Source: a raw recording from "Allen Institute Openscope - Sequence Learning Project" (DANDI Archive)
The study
Head-fixed mice on a running wheel passively watch three 2 s greyscale natural movie clips (A, B, C) while a multi-plane two-photon microscope images four visual cortical areas at two depths each. Random-order sessions come before and after training with the fixed sequence A-B-C. The project asks whether cortical neurons come to predict a learned sequence, and whether this is common to several areas.

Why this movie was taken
It is one excerpt of many recordings, not chosen for its content. Awake male mouse 683238 (100 days old, Cux2-CreERT2;Camk2a-tTA;Ai93), first training session on record, 33 min in, repeats 328-338 of 500; recorded running speed 0 throughout. Primary visual cortex, 265 µm deep. GCaMP6f in upper-layer excitatory neurons brightens when a cell fires. Left: fluorescence. Right: same field as dF/F against each pixel's median in this clip, black 0% to white +51%; dim pixels damped, flickering speckle is noise. 142 frames over 59.32 s, about 0.42 s each, 4 raw frames averaged; motion-corrected, cropped, shrunk, smoothed. Pixels 1.21 µm. Clips run back to back: A starts at -1.2, 4.8, 10.8 s and so on about every 6 s; B follows 2 s and C 4 s after each A. Averaging hides fast timing; steadily active cells may look dark on the right.

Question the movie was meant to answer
Which cells in this field change brightness, when, and is there any consistent relation to the clips?

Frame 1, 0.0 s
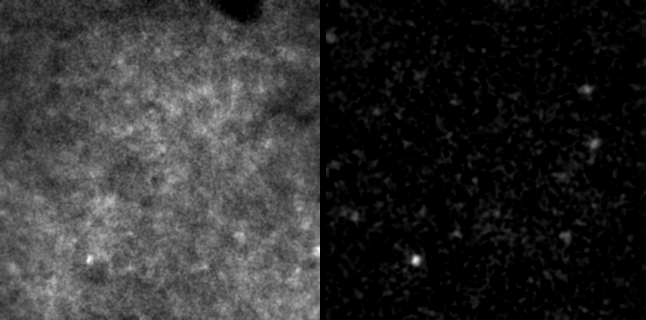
This is a sheet of upper-layer excitatory neurons in primary visual cortex, embedded in a felt of dendrites and axons. Thalamic and local cortical input drives these pyramidal cells, local inhibition restrains them, and feedback and arousal adjust their responses. Spikes open calcium channels, and the calcium that enters makes GCaMP6f brighten within a fraction of a second, then fade over several tenths of a second or longer as it is cleared. In other work, upper-layer V1 cells fire sparsely and selectively to natural movies. With the mouse on its first training session and sitting still, this clip can show whether any cell recurs at one point of the 6 s A-B-C cycle, but cannot alone show learned prediction.

Now, about 1.2 s into clip A, the population is mostly quiet. Diffuse neuropil fluorescence fills the tissue, and the dark gaps at its margins are probably blood vessels shadowing it. One compact source at lower left is strongly above its median, and it is also bright in raw fluorescence, so it has probably just fired; it could be a soma or a thick process. Two sources at upper right and one at lower right are weakly raised. A bright source at the right edge shows no matching rise, so it may be steadily bright. One frame cannot link any of them to clip A.

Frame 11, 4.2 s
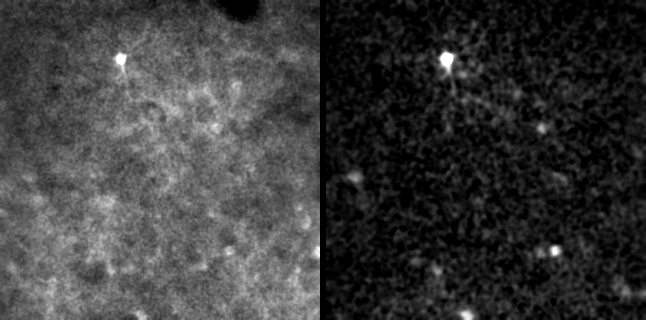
One upper-left neuron has now probably fired a burst of spikes: it was only faintly raised about 0.6 s into clip C, and by 1.4 s into C its soma far outshines its surroundings. A thin process running down from it, then fainter obliquely toward the centre, brightens too. It is probably a dendrite, where back-propagating spikes would open calcium channels, though an axon is possible.

Other cells come and go singly. The lower-left source had faded by 0.8 s, fitting a brief transient. A different upper-left cell rose briefly 0.5 s into B. The right-edge source is not steady: it surged between 0.5 and 0.9 s into B and then decayed, so it probably fired in mid-B. Several right-side sources were weakly raised later in B, and a lower-right one stayed raised into the first moments of C. Now two sources near the bottom and a few weaker ones join the bright cell, with raised neuropil, suggesting shared input, though a small depth shift could contribute. One pass cannot establish clip tuning.

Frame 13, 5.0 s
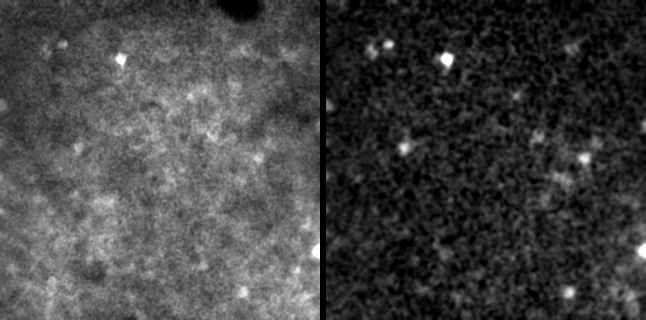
The active set turns over across the C-to-A switch while the neuropil climbs to its highest level so far, about 6.5% above its median at 0.2 s into A, so drive or recent firing was broad at the switch. Most cells fire briefly while one holds its signal. The burst neuron's soma stays far above its median, but its process has faded. Thin dendrites clear calcium faster than a soma because they have more membrane per volume, so this fits slow somatic decay, perhaps with further spikes; a slight depth shift could also hide the process.

The two cells near the bottom that were active at 1.4 s into C dim by 1.8 s and are gone by 5.0 s, so any input they shared was brief. At 1.8 s an upper-left cell and another lower-right cell brighten, before A begins, so A's onset did not drive them; both are fading now.

At 0.2 s into A, the right-edge source rises steeply, with single cells at mid-left and mid-right and a weakly raised one at upper right. These could be early A responses, but calcium lag and averaging leave late C possible.

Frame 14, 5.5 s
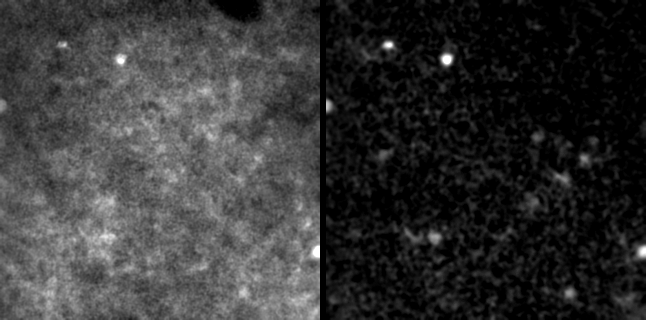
By 0.7 s into A, activity has passed to other cells, and the diffuse neuropil signal has fallen back from its peak at 0.2 s to only about 2% above its median. Neuropil sums calcium in many dendrites and axons, so the fall suggests that the broad drive around the clip switch was brief; a small depth shift could also contribute.

The single cells at mid-left and mid-right that rose at 0.2 s have largely faded, the mid-left one almost completely. Such quick loss fits only a few spikes, as GCaMP6f decays fast after small calcium loads. The burst neuron and right-edge source remain far above their medians, fitting larger loads or continued firing.

Meanwhile a left-edge source brightens, and a lower-left one appears with a short process beside it, possibly its dendrite. Of two adjacent upper-left sources, one fades while its neighbour stays bright, so neighbours are not simply firing together. These new rises are better candidates for A responses, but need to recur near 11.5 s.

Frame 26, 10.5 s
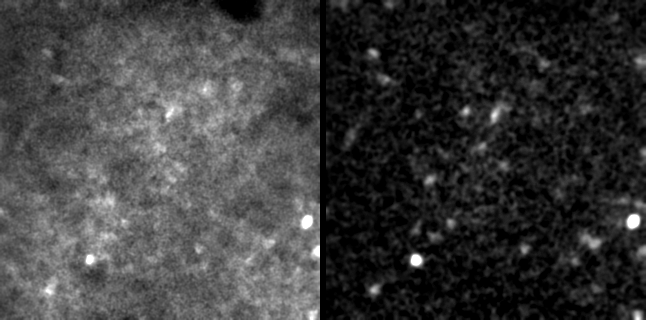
The population falls nearly silent late in A, then recruits new cells through B and C. By 1.5 s into A most active cells and the neuropil have dimmed together, fitting a pause in shared drive, though a depth shift could do the same. The burst neuron is almost dark by then, so it had probably stopped firing. A cell near the lower-right margin flares, and an upper-right cell joins it at 1.9 s into A and decays early in B.

Between 0.3 and 0.8 s into B the right-edge source surges, at nearly the same point as in the first B, and one lower-left cell fires strongly with it. By 1.2 s a chain of lower-left sources, probably several cells, and several right-side cells are bright. Most fade by C's onset, when two other left-side neurons take over. By 1.7 s into C, two cells, at lower left and near the right edge, have become strongly active, with neuropil raised.

The burst neuron stays quiet in this C, which weakens a reliable C response. The right-edge source's timed repeat is the first sign of a clip-locked cell, but two cycles could agree by chance.

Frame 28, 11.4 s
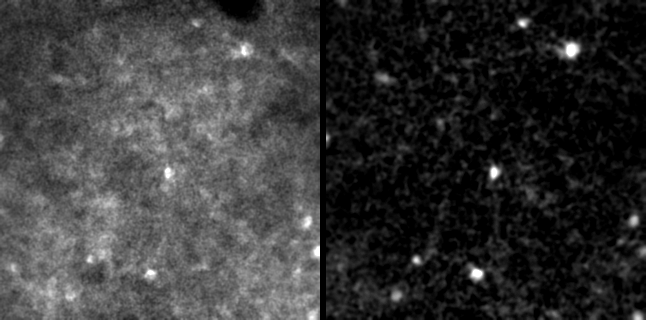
Early in A, activity passes to a new set of neurons as the two strongest late-C cells decay. Those two, at lower left and near the right edge, fade stepwise over 0.9 s, fitting calcium clearance after firing slowed or stopped. At 0.1 s into A a mid-left cell flashes and is gone by 0.6 s. It lies at the same site as the mid-left cell of 5.0 s, and nearly the same phase, so it is probably the same neuron firing around the C-to-A switch; the earlier mid-right cell does not return.

By 0.6 s into A, an upper-right cell, a central cell and one near the bottom are strongly active, all absent or barely raised half a second earlier, so each probably fired several spikes. A very faint line below the central cell may be its dendrite. The upper-right cell was weakly raised at 0.2 s into the last A, so it may be an A cell whose response varies in size; the other two have no counterpart there.

The neuropil eases again, as it fell by 0.7 s into A last cycle. A repeat at the same phase favours falling shared drive after the C-to-A switch, though a depth shift remains possible.

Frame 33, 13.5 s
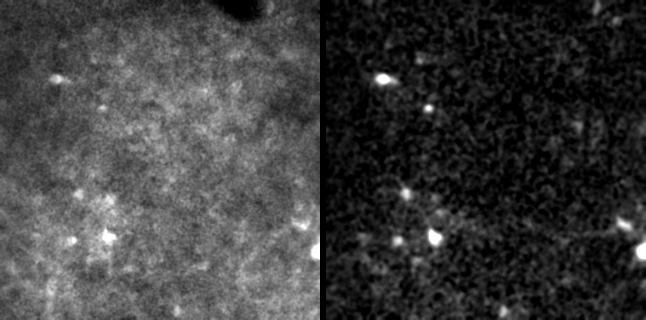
The sparse turnover continues through late A, then a local group fires in B. The three strong early-A cells dim sharply by 1.0 s into A, as if firing had stopped, while neuropil reaches its low and then partly recovers before B. New cells flare at 1.4 and 1.8 s into A, so the near-silence seen late in the last A did not repeat. Two appear as rings, as expected of somata whose nuclei exclude GCaMP6f.

One upper-left neuron brightens from 1.0 s into A and stays bright into B, so it probably kept firing across the switch. At 0.2 s into B a right-side source lights with a long, thin process, probably a dendrite; at 0.6 s the source is still bright while the process is fainter and broken, so the thin part is losing its signal first.

By then several lower-left cells and nearby neuropil are raised, and the right-edge source has surged. One of the lower-left cells fired at this phase in the last B too. The right-edge source has now surged at the same point in three successive Bs, making it the best B candidate, though its early-A rise argues against exclusive tuning.

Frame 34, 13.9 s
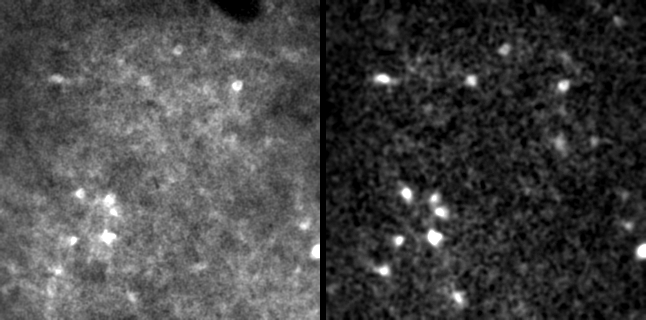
The lower-left neurons are now recruited together, about 1.1 s into B. Three members that were barely raised 0.4 s ago are now strongly active, their neighbours hold or gain signal, and two more cells light farther down. Such a fast joint rise fits a shared input, from the clip or from local excitatory connections, driving several spikes per cell. The sources are separate and compact, which favours several somata. At least three of the sites also rose in the last B, though other members of that earlier chain are weak now, so the two groups overlap without being identical. No such group was noted in the first B.

Recruitment is not only local: neuropil reaches its highest level so far, about 7% above its median, and three upper cells brighten, one a ring-shaped soma. The small upper-left source and the one near the bottom vanish, and the right-side source weakens as its long process disappears, so their firing was probably brief. The right-edge source and the persistent upper-left neuron stay high.

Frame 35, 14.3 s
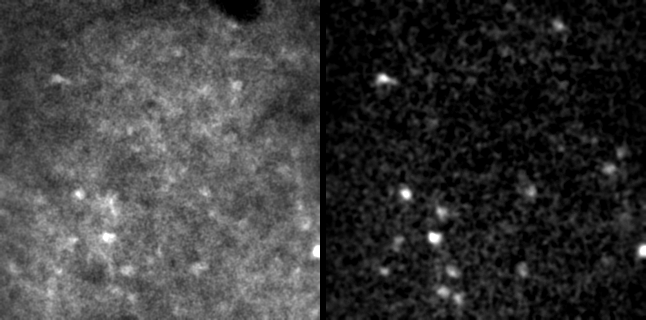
The co-active lower-left group breaks up by 1.5 s into B, so its shared drive was brief or its members differ in how long they fire. Two neurons stay strongly bright and have probably kept spiking. One has faded from view, and three others dim as calcium is cleared. Two more light up weakly just below, so activity moves on within this neighbourhood rather than simply ending.

The three upper cells lose nearly all their signal in 0.4 s, fitting short bursts, while single cells at upper right, right of centre, near the right margin and near the bottom rise weakly. Neuropil dims across the field too. This dip falls mid-B, so such dips are not confined to the C-to-A switch, and the earlier link to that switch is weakened. Joint loss of cells and neuropil also makes a small depth shift a real alternative.

The right-edge source and the persistent upper-left neuron, with a short process beside it, stay high.

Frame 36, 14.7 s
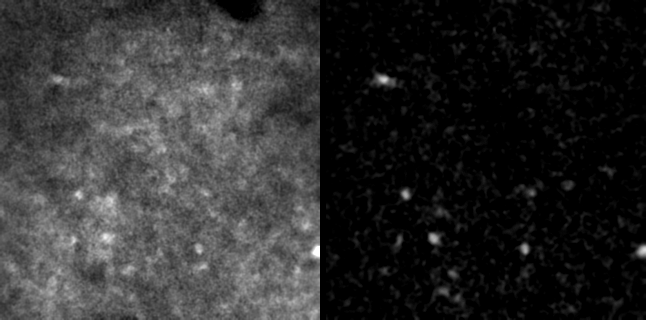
The lower-left group is now shutting down at the end of B, about 1.9 s into the clip. Its two strongest neurons lose roughly half their signal in 0.4 s while staying in place, fitting calcium clearance after their spiking slowed or stopped. Their neighbours fade to faint remnants, and the weak cells at upper right and near the right margin are almost gone. This decline comes before C begins, so C's onset did not cause it.

One neuron right of the group runs against the trend. It was dark at 14.3 s and is now strongly raised, also visible in raw fluorescence, so it has probably just fired several spikes late in B. The weaker cell just below it has faded.

Neuropil falls further, suggesting that shared drive is still dropping. A depth shift could dim many structures and reveal another, so it is not excluded. The persistent upper-left neuron dims only modestly, and the right-edge source stays high.

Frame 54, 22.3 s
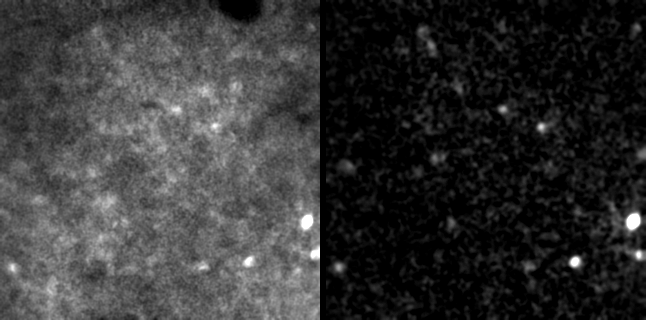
The population completes another cycle of sparse turnover, in which some cells return on time and others fail. The right-edge source and most of the lower-left group stay quiet in B. But at 1.2 to 1.3 s into B one lower-left cell and one at the bottom right of centre fire at the same sites and phase as two cycles ago, so part of the B response repeats. Early in A, the ring-like upper-right neuron of 11.4 s also fires again, more weakly.

C has several returning cells. The cell just above the right-edge source, bright at 10.5 s, fires again late in the next C and more strongly in the one after. A lower-right cell that was strong in the C at 10.1 s fires again late in B and hard at 1.0 s into C. Another repeats in the first 0.6 s of C, and one at the lower-left margin fires in both new Cs, so some of these responses are probably driven by the clip.

Neuropil rises again at 1.3 to 1.7 s into B and at 1.0 to 1.4 s into C. The persistent upper-left neuron fades early in A, after about 6 s of raised signal.

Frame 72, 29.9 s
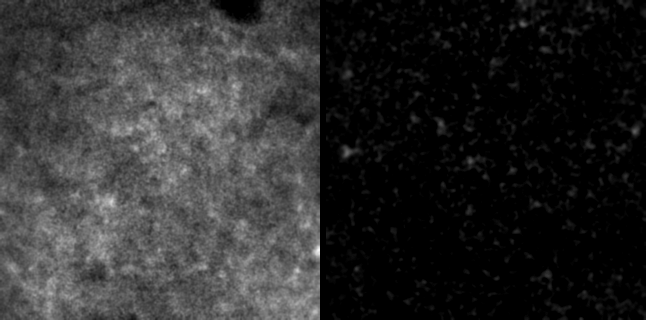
The population drops into a quieter state, yet some cells keep their place in the cycle. At 0.3 s into A the ring-like upper-right neuron fires strongly again, its third clear early-A response running, and a left-edge source flares as it did at 5.5 s. By 0.8 s the late-C cells have gone dark except the one just above the right-edge source, whose burst is still clearing. A soma-sized right-side source brightens at the A-to-B switch and is gone by mid-B.

The right-edge source surges again at 0.8 s into B, but briefly. By 1.3 s the B cell at the bottom right of centre fires strongly, its partner in the lower left is raised, and neuropil rises modestly. Both cells have now fired at this phase in three Bs. One member of the earlier lower-left group follows from late B into early C.

The strongest C cells mostly fail this time, and by 1.3 to 1.8 s into C the field is almost silent. At the next A neuropil rises briefly and the upper-right neuron responds weakly, so the clip may still drive cells at lower gain, perhaps from lower arousal or adaptation.

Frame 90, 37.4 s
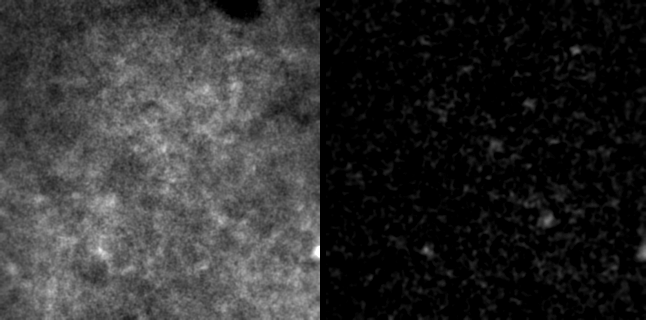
The quiet state lifts only slowly. The population is almost silent from late A into B, and neuropil does not rise in mid-B this time; only the right-edge source makes a short, weaker rise at 0.7 s. Upper cells fire late in B, and then at 0.3 to 0.7 s into C a compact lower-left source shines strongly, also in raw fluorescence. It sits at the same site as the early-C cell of the first and third full cycles, so it is a credible C cell that skips repeats. Two lower-right cells and several upper-right ones join, at least two of them at sites active in earlier Cs. This fits renewed clip-driven firing, perhaps with recovering arousal.

By 0.1 s into A nearly all these signals have gone, and an elongated right-side source, perhaps two touching somata, is active instead; late-C spikes could explain it. The ring-like upper-right neuron rises weakly at 0.5 s into A, on time again. Late A is quiet, with low neuropil and one clear lower-right cell.

At 0.6 s into B a different lower-right neuron is active and the right-edge source rises once more. It has now risen at this phase in six of seven Bs, so a B response is likely.

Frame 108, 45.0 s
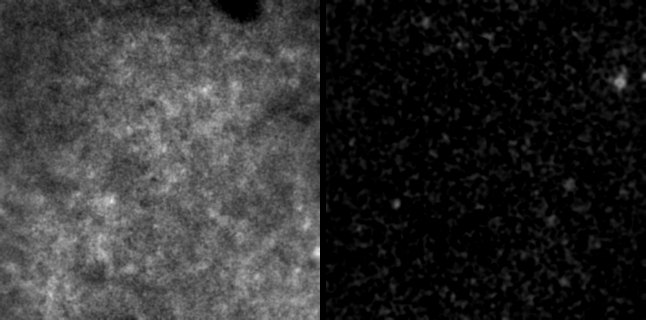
The sparse population fires strongly in A this time, so the earlier idea of a quieter A no longer holds. In mid-B the neuropil rises and an upper-right cell is active; by B's end firing is minimal, with one bright lower-right cell. An upper cell is active from 1.2 s into C, stays bright at 0.4 s into A and is weak by 1.7 s, fitting spikes that span the switch.

A mid-left cell is bright as C gives way to A, at the same site as the mid-left flashes of 5.0 and 10.9 s. It therefore fires around the switch and skips some repeats; the mid-right cell at 0.4 s is not the earlier one. The ring-like upper-right neuron stays silent. From 1.2 to 1.7 s, two upper-right cells far exceed their medians, one with a faint oblique trail, probably a dendrite. The other upper-right cell also fired late in the second A shown, and a bright upper cell flared at this phase once before.

Neuropil stays high through B, while these cells dim. This may be recurring input through axons, dendrites or out-of-focus cells, though a depth shift remains possible. The right-edge source stays quiet, its second miss. Early C is nearly silent, apart from one clear upper-right cell.

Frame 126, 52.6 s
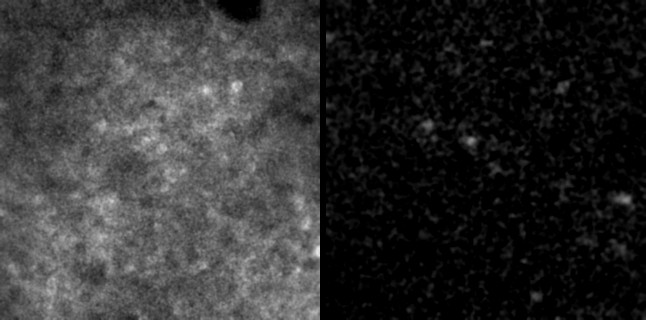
The neurons fire in brief waves between near-silent moments, and the strongest comes in B, again with raised neuropil. The field is almost silent for the first second of C and sparse at 0.7 s into A, where the ring-like upper-right neuron misses a second time. By the A-to-B switch four separate cells are active, one of them the upper-right cell that fired at this switch in the last cycle, so late-A spikes must have driven most of that calcium. At 0.7 s into B the right-edge source rises on time again, having missed only two Bs. By 0.7 to 1.2 s other cells replace the first set and neuropil rises across the field. Neuropil was also high near this phase in most earlier Bs: a shared drive that repeats while many of the active cells vary, though a depth shift remains possible.

By 0.5 s into C this has collapsed. Two adjacent upper-right cells flash at 0.8 s. At 1.8 s the central and upper-right cells from the A-to-B switch are raised again, the upper-right one only faintly, so they probably respond in more than one clip, or spontaneously. An elongated right-side source also brightens, but it lies too far from the earlier C cell beside the right edge to be that cell.

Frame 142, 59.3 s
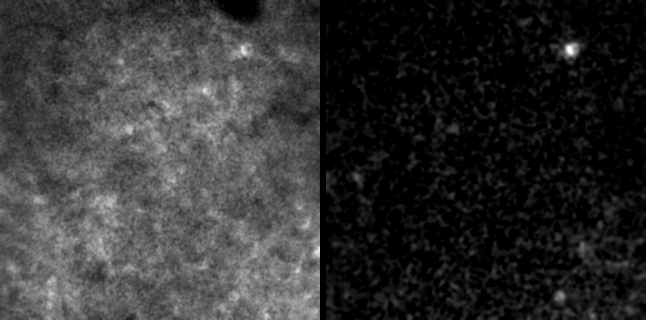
The neurons repeat last cycle's rhythm of a surge from late A into B, then collapse in C, and the best clip-locked cell returns. At 0.5 s into A the ring-like upper-right neuron fires strongly, with few other cells active. At 1.7 to 1.9 s an upper cell, another upper-right cell and a right-side cell are strong. That other upper-right cell has fired at the A-to-B switch in three successive cycles. It falls to about a third by early B and is bright again at 1.1 s, so it fired twice and did not fire throughout.

The right-edge source makes a small, brief rise at 0.6 s into B. By 1.1 s, lower-right cells and one at the bottom margin have joined, and neuropil is raised again. By 0.4 s into C, neuropil has fallen and only a lower-left cell stays strong, fitting shared drive that ends, though a depth shift remains possible. A left-side cell fires later in C.

At 0.4 s into the last A the ring-like neuron fires strongly once more. Across the clip it is clear in seven early As, weak in one and absent in two, so it is a reliable A cell of varying strength. The right-edge source rose in eight of ten Bs. These are clip responses; a fixed order alone cannot show learned prediction.

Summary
Thalamic, local and feedback inputs excite upper-layer pyramidal cells in V1, while local inhibition keeps firing sparse. Spikes admit calcium, so GCaMP6f reports bursts that fade as calcium is cleared. In this still mouse, small sets of cells fired in turn against a mostly quiet population, and many returned at the same point of the A-B-C cycle, with strength that varied from strong to absent. A ring-like upper-right neuron fired 0.2-0.6 s into A. The right-edge source surged 0.5-0.9 s into B. Other cells recurred in mid-B (8.0, 20.2 and 26.1 s), in early or late C, or at the A-to-B switch. Some events were not repeated: an upper-left neuron burst at 4.2 s, its thin process fading before its soma; a lower-left group fired together near 13.9 s, only partly as in the B before; another upper-left neuron stayed raised from about 11.8 to 17 s. Firing was densest at 9.7-14.3 s and nearly stopped near 30.3-31.1 s and, briefly, near 36.6-37.0 and 45.4-46.7 s. Neuropil peaked in mid-B and again around the C-to-A switch.

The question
Yes, there is a consistent relation to the clips, though single cells skip repeats. Of about 200 active sites, 65 repeated at one phase of the 6 s cycle beyond what shifting each cycle at random would give (p < 0.01; about two expected, none found with false 5.2 or 6.8 s cycles). The ring-like neuron was clear in seven of ten As, weak in one and absent in two, and stayed near baseline elsewhere; the right-edge source rose in eight of ten Bs, but also at times in A and C. Comparing each frame with the average pattern of the other cycles named the right clip in 76% of frames, against about 33% by chance. Neuropil was about 2% above its median 1.0-1.5 s into B and 1-2% below it late in A and early in C.

These are mainly responses to the clips, not shown predictions. The same field, filmed the day before in random order, gave the right clip in 77% of clip frames when compared with the patterns found here (37% by chance). There the ring-like neuron fired strongly in A after grey and in A after A, weakly or not at all in two other As. Three days after the day-before recording, during later training, the match was 73%. In other work, V1 cells respond to natural movies in sparse episodes that keep their timing but vary in gain (PMC8397750), and nearly all V1 units are movie-modulated, also in immobile mice (PMC10619982).

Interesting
The cells kept their phase but not their strength: the ring-like neuron went from about 67% to 20% above its median, then to nothing, then back to 53%. Changing cortical gain, rather than changing tuning, may explain why single passes look unreliable; confidence is moderate. Response size in all 500 repeats, compared with pupil size and with the other seven planes, would test whether gain varies together across cells.

Neuropil rose in mid-B in most repeats while many bright cells differed. In other V1 work, neuropil responses were more reliable than those of nearby cells (PMC5519560). A depth shift is less likely as the cause, because tissue structure looked the same at high and low neuropil and the profile was similar in the later training session; confidence is moderate. Imaging thalamic or feedback axons could identify the source.

The lower-left neurons rose together within 0.4 s at 13.9 s, then dimmed at different rates. They may be a local assembly sharing input or connections; confidence is low, as only part of the group recurred. Correlations across all repeats after removing the average clip response, and holographic stimulation of single members, would test this.

